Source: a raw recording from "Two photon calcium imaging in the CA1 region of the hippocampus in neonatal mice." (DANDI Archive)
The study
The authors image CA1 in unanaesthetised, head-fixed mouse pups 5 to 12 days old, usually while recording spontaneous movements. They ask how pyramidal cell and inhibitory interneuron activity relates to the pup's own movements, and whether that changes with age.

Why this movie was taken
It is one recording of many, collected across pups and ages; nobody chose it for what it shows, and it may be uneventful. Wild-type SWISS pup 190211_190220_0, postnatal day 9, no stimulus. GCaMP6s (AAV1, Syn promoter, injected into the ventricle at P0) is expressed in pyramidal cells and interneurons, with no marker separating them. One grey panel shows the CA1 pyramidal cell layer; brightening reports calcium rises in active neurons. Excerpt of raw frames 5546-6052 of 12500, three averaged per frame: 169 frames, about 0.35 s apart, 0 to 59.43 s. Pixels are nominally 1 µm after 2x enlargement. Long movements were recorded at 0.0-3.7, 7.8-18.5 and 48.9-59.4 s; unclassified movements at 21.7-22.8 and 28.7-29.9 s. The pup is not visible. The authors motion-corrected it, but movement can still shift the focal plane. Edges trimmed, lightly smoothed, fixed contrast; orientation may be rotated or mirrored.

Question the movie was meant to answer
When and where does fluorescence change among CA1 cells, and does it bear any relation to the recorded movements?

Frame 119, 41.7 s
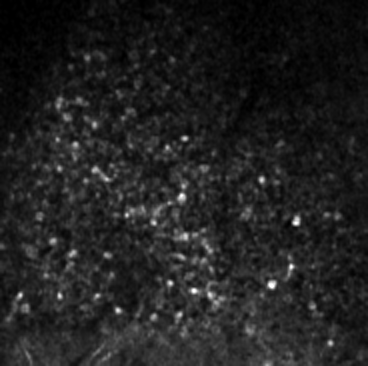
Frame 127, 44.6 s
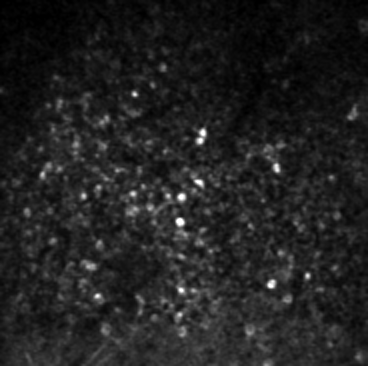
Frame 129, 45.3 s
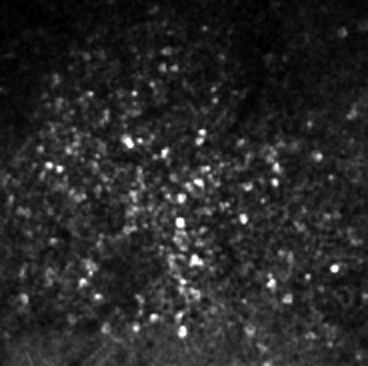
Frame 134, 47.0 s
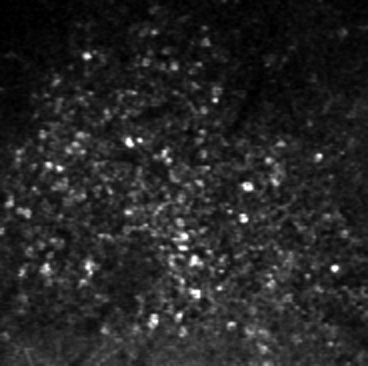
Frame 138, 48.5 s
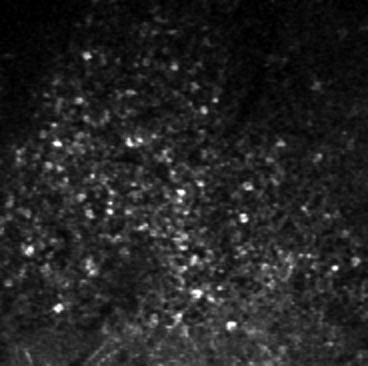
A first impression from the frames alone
The largest rest event coincides with a reversible loss and return of landmark processes, so an unrecorded movement may lie under it. The curved central process is clear at 41.7-44.6 s, absent at 45.3-45.6 s and back in the same place at 47.0-47.4 s. The lower-margin straight processes are visible up to 44.6 s, weak or absent at 45.3-47.0 s and visible again by 48.5 s. The bright-soma count doubles and peaks inside this window. A brief depth excursion that reverses is a better fit than slow drift, and it occurs when no movement was recorded. The excursion may come from a small unscored twitch or postural change, which could itself have triggered a burst. It may instead inflate a weaker burst by bringing in another plane. Two central somata stay bright in place across the change and then fade slowly, so some firing is real. The strongest evidence for movement-independent activity therefore needs this check first.

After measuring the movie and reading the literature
Slight image disturbance beneath a resting hippocampal burst
In one clip from a nine-day-old mouse pup, the largest burst of hippocampal activity came with a slight disturbance of the image although no movement was recorded, but the cells lit up one after another over more than a second, which a single sudden shift of the image would not produce.

The tests that would settle this, the raw paw trace and the motion-correction shifts, cannot be run on these files. The recount the first reader proposed was run but has no power: new cells fall on previously visible sites as often at scored movement onsets (31 of 80, 26 of 69) as in this burst (62 of 158), and maps from other times do nearly as well. I no longer use it.

What remains is one burst in one P9 pup. Its landmarks behave less neatly than described. The curved process fades from 42.1 s, before the burst, and returns gradually by 46.7 s. The straight pair never disappears. The left stroke is weak from 42.5 to 47.8 s and fluctuates elsewhere. Such separate, gradual changes suit calcium signals in processes; that is inference.

At burst onset the image is disturbed. In two successive steps 28 of 170 and 23 of 162 bright somata lose over half their signal, above every other rest interval. Yet raw-intensity losses are ordinary, and simulated brightening accounts for part of the effect, or plausibly all of it if the whole burst increment is used (14% of runs). Fine pixel noise shifts in all five regions from 44.6 s, but a similar shift occurs at rest at 25 s. A small displacement or registration change is somewhat more likely than not.

The better-tested claim is that one sudden shift did not make the burst. Of 160 new cells, only 45 reach half-rise in the commonest frame and 59 do so at 45.6 s or later. A step implanted in real quiet noise puts 149-155 of 160 in one frame. Gains greatly outnumber losses, and fading is gradual. A slower shift could also stagger onsets, and a minority of cells, perhaps 25 of 158 and at most about a third if planes swap cells evenly, could have come into view.

Processing matters. Three raw frames were averaged, which could spread a step over two displayed frames but not over 1.5 s. Authors' registration could itself cause the fine-noise change. The excerpt holds only one event of this size, chosen because a reader flagged it, so the rarity of its losses is not an unbiased probability.

None of three other movies shows a clear repeat; two have too high a noise floor to count much.

The paper already allows for undetected movements. The nearest work, PMC9762703, describes neonatal CA1 bursts and discards z-drift periods. What is new is only this single case. Seen: a disturbed image and staggered recruitment. Untested: its cause, and whether it triggered the burst.

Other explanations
1. Depth change that makes most of the burst (first reader's stronger form). For: excess one-step losses. Against: a single step fails the implant test, and gains far exceed losses. A slow depth change is untested. About 10%.
2. Depth change that adds a minority of cells. Compatible with all counts; about 40%.
3. No movement; landmark changes are calcium signals in processes. For: separate, gradual time courses, fade from 42.1 s, raw losses in rest range. Against: excess losses and fine noise. About 60% for the landmarks, about 35% for everything at 44.6 s.
4. Registration pulled by bright cells. For: rest activity at 25 s also accompanies a fine-noise change, and horizontal noise dips briefly at 37.1-37.5 s. Against: little lasting change at the 37-39 s event (vertical 0.697 to 0.674, horizontal 0.835 to 0.841). About 20%.
5. Unscored twitch or posture change that triggered the burst: not testable here; about 15%.
Rivals overlap, so these do not sum to 100%.

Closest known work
Nearest: PMC9762703 (opened, passages): in vivo network bursts in neonatal CA1, NoRMCorre, a correlation-based residual-drift metric, z-drift periods discarded. Differs: mostly under nitrous oxide; passages read do not ask whether a given rest burst coincides with an unscored shift. Left as new: only this single frame-level case.
PMC9363116 (opened, passages): same dataset and the undetected-movement caveat; no such test in passages read.
PMC7318612 (opened, passages): axial shifts of several microns change apparent calcium signals in behaving adult mice, chiefly in synapses.
PMC7438055 (opened, passages): same group's activity classifier; names X and Y movement as a factor affecting analysis.

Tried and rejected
Visible-site recount (first reader's test), WITHDRAWN as evidence: 62 of 158 new cells lie at previously visible sites (random 9%), like 53 of 153 at 37-39 s, but movement onsets give the same (31 of 80, 26 of 69), and maps from other times give 24-37% against 35% for the preceding map. It cannot detect a plane change. Rises among visible sites, 78 of 344 and 70 of 309, share that limit; falls were more frequent in the burst, 75 of 344 against 51 of 309.
Centroid scatter: reproduced by brightening alone. Rigid shift: too small to inform. Whole-texture correlation: confounded by brightening. Fine-noise change: supporting only, since it also changes at rest. A check and part of a check crashed; redone in checks.
Not possible: the paw trace, video, correction shifts and a depth stack are not in the files.

